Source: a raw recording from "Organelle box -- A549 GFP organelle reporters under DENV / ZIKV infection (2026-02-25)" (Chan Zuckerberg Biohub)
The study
Live A549 human lung adenocarcinoma cells, each well carrying one GFP-tagged organelle marker, were imaged in 3D every 6 h on a spinning-disk confocal in two uninfected wells, one Dengue-virus well and one Zika-virus well per marker. Filming began a few hours after virus was added to the infected wells; no dose is given.

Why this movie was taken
It is one of 17 uninfected control fields (wells A3 and B3) for this marker, to be compared with 9 Dengue and 8 Zika fields; this field is from well A3. It was not chosen for any event and may be uneventful. Left: GFP-tagged NCLN, an endoplasmic reticulum marker, as a maximum projection that may not span the cells' whole depth (gamma 0.7, fixed contrast, brightest parts can saturate). Right: label-free phase of the same field, one plane, reconstructed from brightfield. Scale 0.352 µm per pixel. Only 4 frames, at 0, 6, 12 and 18 h after the first, so cells can move, divide or detach unseen between frames. There is no nuclear or infection channel, and no correction for bleaching, drift or focus was added.

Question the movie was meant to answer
In uninfected cells, what do the NCLN-GFP signal, cell shape, cell number and cell positions look like over 18 h, and does any of these change?

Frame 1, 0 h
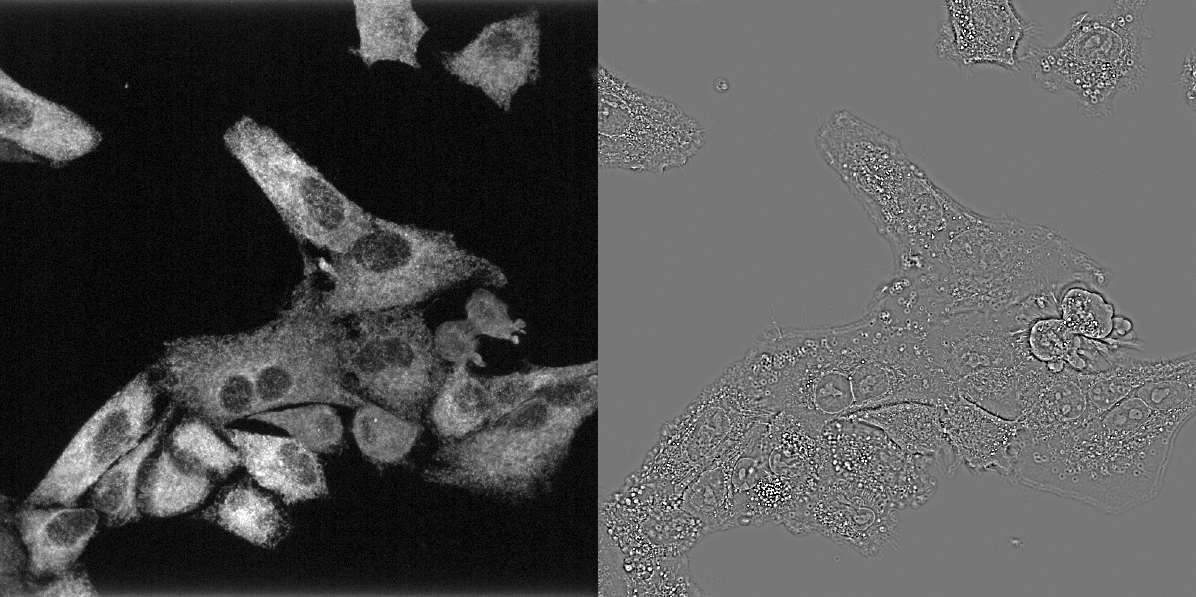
These A549 lung carcinoma cells carry GFP on NCLN (nicalin), a membrane protein of the endoplasmic reticulum (ER). From other work, nicalin joins TMEM147 and NOMO in a complex that helps the ER translocon insert multi-pass membrane proteins [PMC7505659], so the tag follows ER membrane rather than its lumen. Dengue and Zika viruses remodel ER membrane to build replication sites; this uninfected well shows how much ER, shape and cell number vary without them.

The ER looks healthy and interphase-like: NCLN fills the cytoplasm as a fine mesh, is dense around the nuclei, which stay dark, and thins into a lacy network at the spread edges. Compact cells at the island's lower margin are brightest, probably because their ER is packed more densely, although expression may also differ; a maximum projection shows the brightest plane, not the total ER. Most cells are flat and adherent, joined in a loose island with open substrate around it and a few separate neighbours. Two nuclei share seemingly continuous ER in one broad area, suggesting a binucleate cell, but phase shows a short line between them that could be a border or two touching nuclear edges.

At the island's edge, two rounded, blebbing, strongly refractile cells of similar size sit together, seemingly joined through their NCLN, which is rather even and shows no clear nuclear hole. They could be daughters finishing division or dying cells; whether they respread should help decide.

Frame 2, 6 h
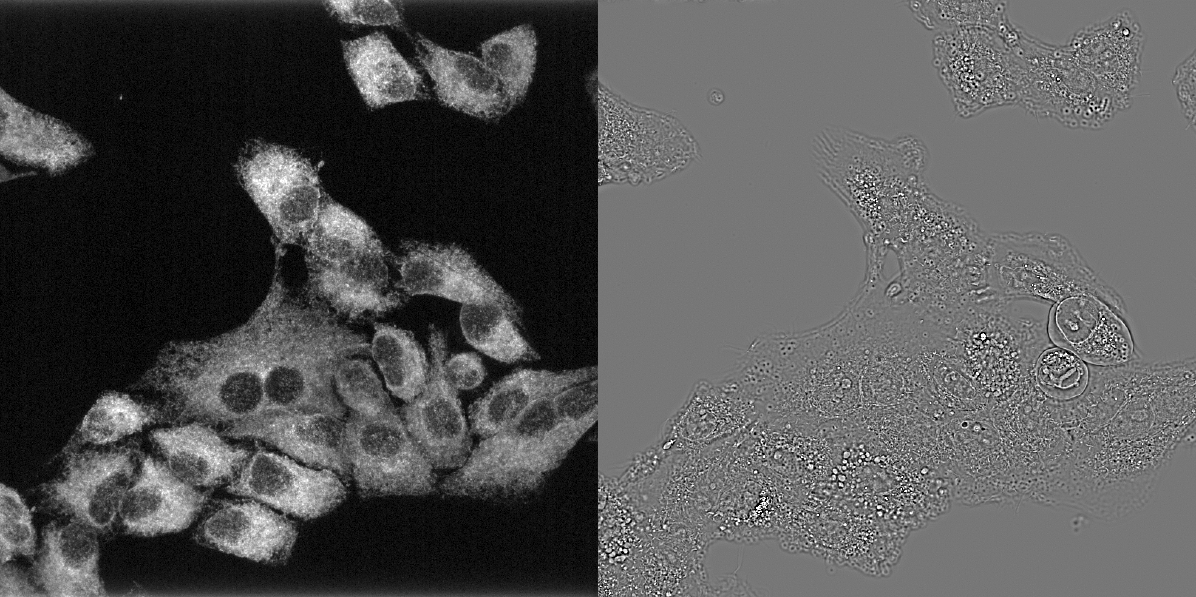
The uninfected population is moving, repacking and probably dividing, while its ER stays healthy; ER-bearing area rises from 37 to 41% of the field. In two places one nucleus at 0 h is replaced by two touching nuclei in about the same footprint: the right-hand cell of the upper cluster, and the cell behind the long upper one. Division is the simplest explanation, though no mitosis was caught. The upper cluster also gains a cell cut by the field edge, which probably moved in.

The blebbing pair is gone. In its place are an oval refractile cell with a clear nucleus and ER massed to one side, and a smooth round cell whose NCLN is only about 13 µm across. If these are the same two, one is recovering while the other stays rounded, but identity is lost over 6 h. In phase the round cell is packed with granules and holds a straight bar about 7 µm long. That could be a metaphase plate seen edge-on, but NCLN shows only small pits rather than a cleared spindle, so a shrinking, dying cell is at least as likely.

Two compact cells below the broad cell have flattened, closing gaps in the island, whereas the long upper cell has shortened by about a fifth in area, leaving fine retraction fibres. Its mean NCLN hardly changes, about 4% higher, so its ER is mostly rearranged with the cell body. The paired nuclei still share unbroken NCLN and have enlarged, but phase still shows lines between them, so the binucleate reading is neither strengthened nor excluded.

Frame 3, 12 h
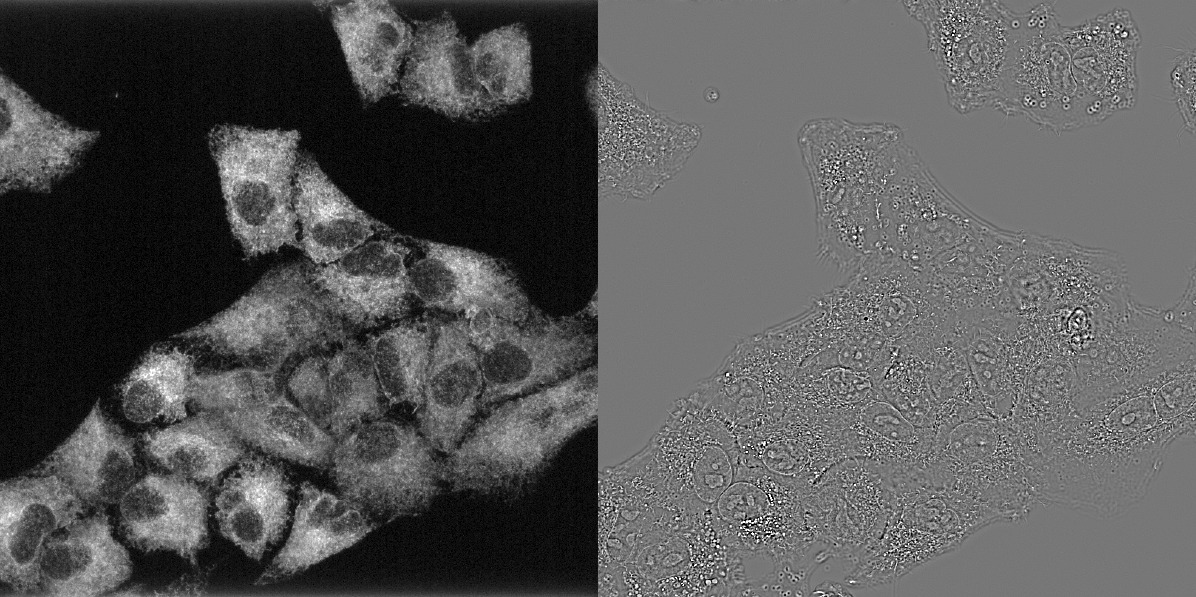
The island is knitting into a more continuous sheet as its cells spread and fill gaps, and ER-bearing area rises from 41 to 51% of the field. The upper cells have flattened: the one that trailed retraction fibres now has a broad, smooth front and over half as much area again, and the hole beneath it has closed. Behind it, the nuclei that touched at 6 h now lie in separate ER territories with a narrow gap between, as expected of daughter cells. NCLN remains a fine reticular mesh around dark nuclei, so the ER keeps its normal organisation. Mean NCLN per area is about 7% lower across the field and 12% lower in the upper cell, probably because spread cells pack ER less densely, though bleaching or focus could contribute.

Both refractile cells are gone. A large flat cell now nearby may be the oval one respread, which fits recovery from rounding. Beside its nucleus, where the oval cell had been and about 18 µm from the round cell's former place, a dense refractile body coincides with an NCLN-rimmed ring about 7 µm across. It may be the remains of the round cell, engulfed or stuck to its neighbour. Neither identity is certain.

The paired nuclei no longer stand out in NCLN, and the broad cell's ER covers less area. Phase still shows one nuclear outline with nucleoli there and a second group of nucleoli beside it, so ER lying over the nuclei may hide them; the binucleate reading remains unproven. At the lower margin, one cell has several dark lobes in its ER within a single indented outline in phase, so a lobed nucleus is more likely than vacuoles.

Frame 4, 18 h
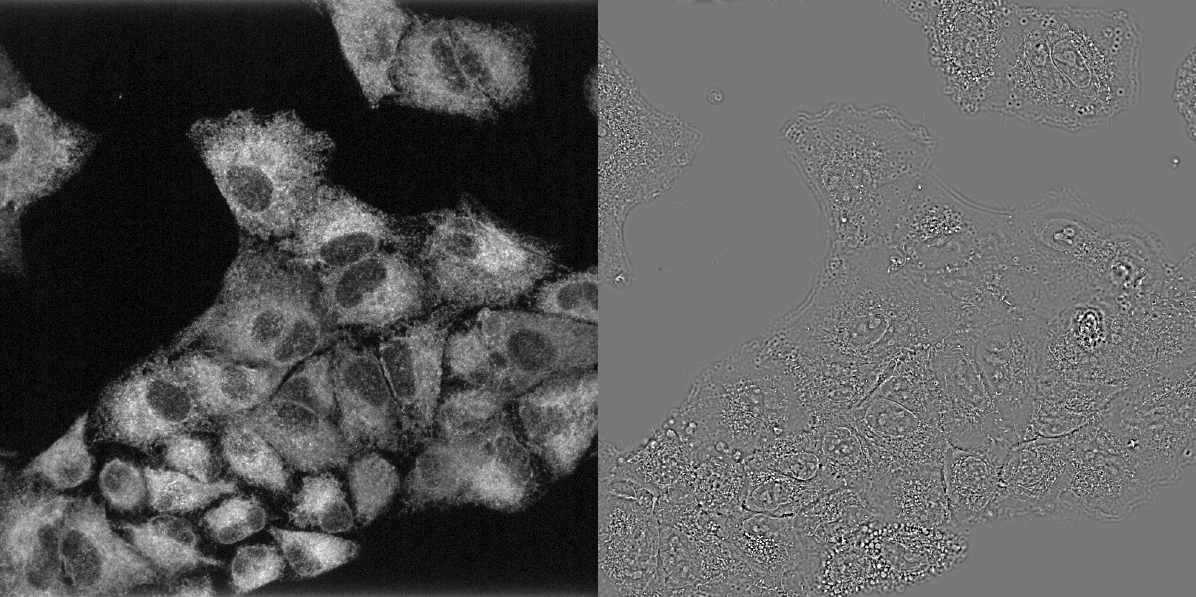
The uninfected population is still crowding and moving while its ER stays reticular; ER-bearing area reaches 56% of the field. Along the lower margin, about ten NCLN-filled cell bodies near 260 µm² sit where about five near 575 µm² were at 12 h. Division could contribute, but doubling in 6 h would need near-synchronous division, since A549 cells elsewhere take about 21 h per cycle [PMC4964947]; inward migration and contraction of the cell bodies probably add to it. Dark gaps separate their ER, yet phase shows a nearly continuous sheet, so thin, ER-poor edges probably bridge them.

The leading upper cell has fanned out a broad, ragged-edged front with lacy NCLN, growing from about 1,200 to 1,750 µm² while its mean NCLN falls by about a tenth. This is consistent with lamellar spreading onto open substrate, which thins the ER over a wider area. In the upper cluster, two neighbours have flattened together with their nuclei against a shared border.

Two nuclei again share unbroken NCLN in the broad cell, keeping the binucleate reading alive, although overlap or two tightly apposed cells remain possible.

The dense body persists beside the same nucleus with its NCLN-rimmed ring, so it has lasted at least 6 h; it may be debris stuck to or engulfed by that cell. Two adjoining lower-margin cells are coarsely granular, perhaps from vesicles or lipid droplets. No such pair was at this spot at 12 h, so they may have moved in from beyond the field edge.

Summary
NCLN-GFP follows ER membrane; from other work, nicalin helps insert multi-pass proteins there [PMC7505659]. The ER stays a fine mesh around dark nuclei throughout, dense near the nucleus and lacy at spread edges, while the cells carrying it move and change shape. At 0 h, A549 cells form a loose island with open gaps, and two rounded, blebbing cells sit at its edge. By 6 h, one nucleus has been replaced by two touching nuclei in each of two places, probably by division, another cell has entered the upper cluster, and the long upper cell has retracted. By 12 h cells have spread and closed gaps, and the refractile cells are gone, leaving a dense body with an NCLN rim. By 18 h smaller cell bodies crowd the lower margin, and the leading upper cell has fanned out a broad front. Proliferation, adhesion and migration together probably build the denser sheet, although no mitosis was clearly caught and cells could also have entered from outside the field.

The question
The movie answers this partly. NCLN stays reticular and perinuclear in all four frames, with no population-wide redistribution. Its mean level per ER-covered area falls slightly, by about 6% over 18 h, and the brightest regions dim by about 15%; three other uninfected fields also dim (means 9 to 18%) as their cells spread, so this is baseline behaviour, from spreading, bleaching or both. The upper cell shows dilution best: its area more than doubles from 6 to 18 h while mean NCLN falls about a fifth, whereas its retraction at 6 h brightened it by only about 4%. Shapes change repeatedly through elongation, retraction and spreading. ER-covered area grows from 37 to 56% of the field, and recognisable nuclei rise from roughly 25 at 0 h to 35 at 18 h, by eye, with overlap and edge cells making this approximate. Positions change as gaps close between 0 and 12 h and the lower margin crowds by 18 h. Six-hour gaps prevent tracking, so division, migration and death cannot be fully separated, and a maximum projection prevents measuring ER per cell.

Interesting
First, the blebbing pair at 0 h becomes, in the same place, an oval cell and a round cell at 6 h, then a dense body with a small NCLN-rimmed ring at both 12 and 18 h. The round cell's 7 µm bar could be a metaphase plate, but the cell is small and granular and may instead have died and been engulfed by a neighbour. A similar rimmed body in the other uninfected well shows that such structures do not need virus. Confidence is low; frequent imaging with DNA, caspase and lysosome reporters and z-sections would test it.

Second, the broad cell shows two nuclei in unbroken NCLN at 0, 6 and 18 h; at 12 h NCLN hides them, though phase still suggests nuclei there. Failed cytokinesis or fusion could produce a binucleate cell, but phase lines between the nuclei at 0 and 6 h leave two tightly apposed cells possible. Confidence is low to moderate; DNA and plasma-membrane labels with tracking would decide.

Third, dark gaps separate the ER of neighbouring cells at 18 h where phase shows a nearly continuous sheet, and in every frame phase detects more cell area than NCLN does. Thin margins may exclude most ER, perhaps because microtubules or actin limit its extension. Confidence is moderate for ER-poor edges and low for the mechanism; membrane and microtubule labels, then cytoskeletal drugs, would test both.

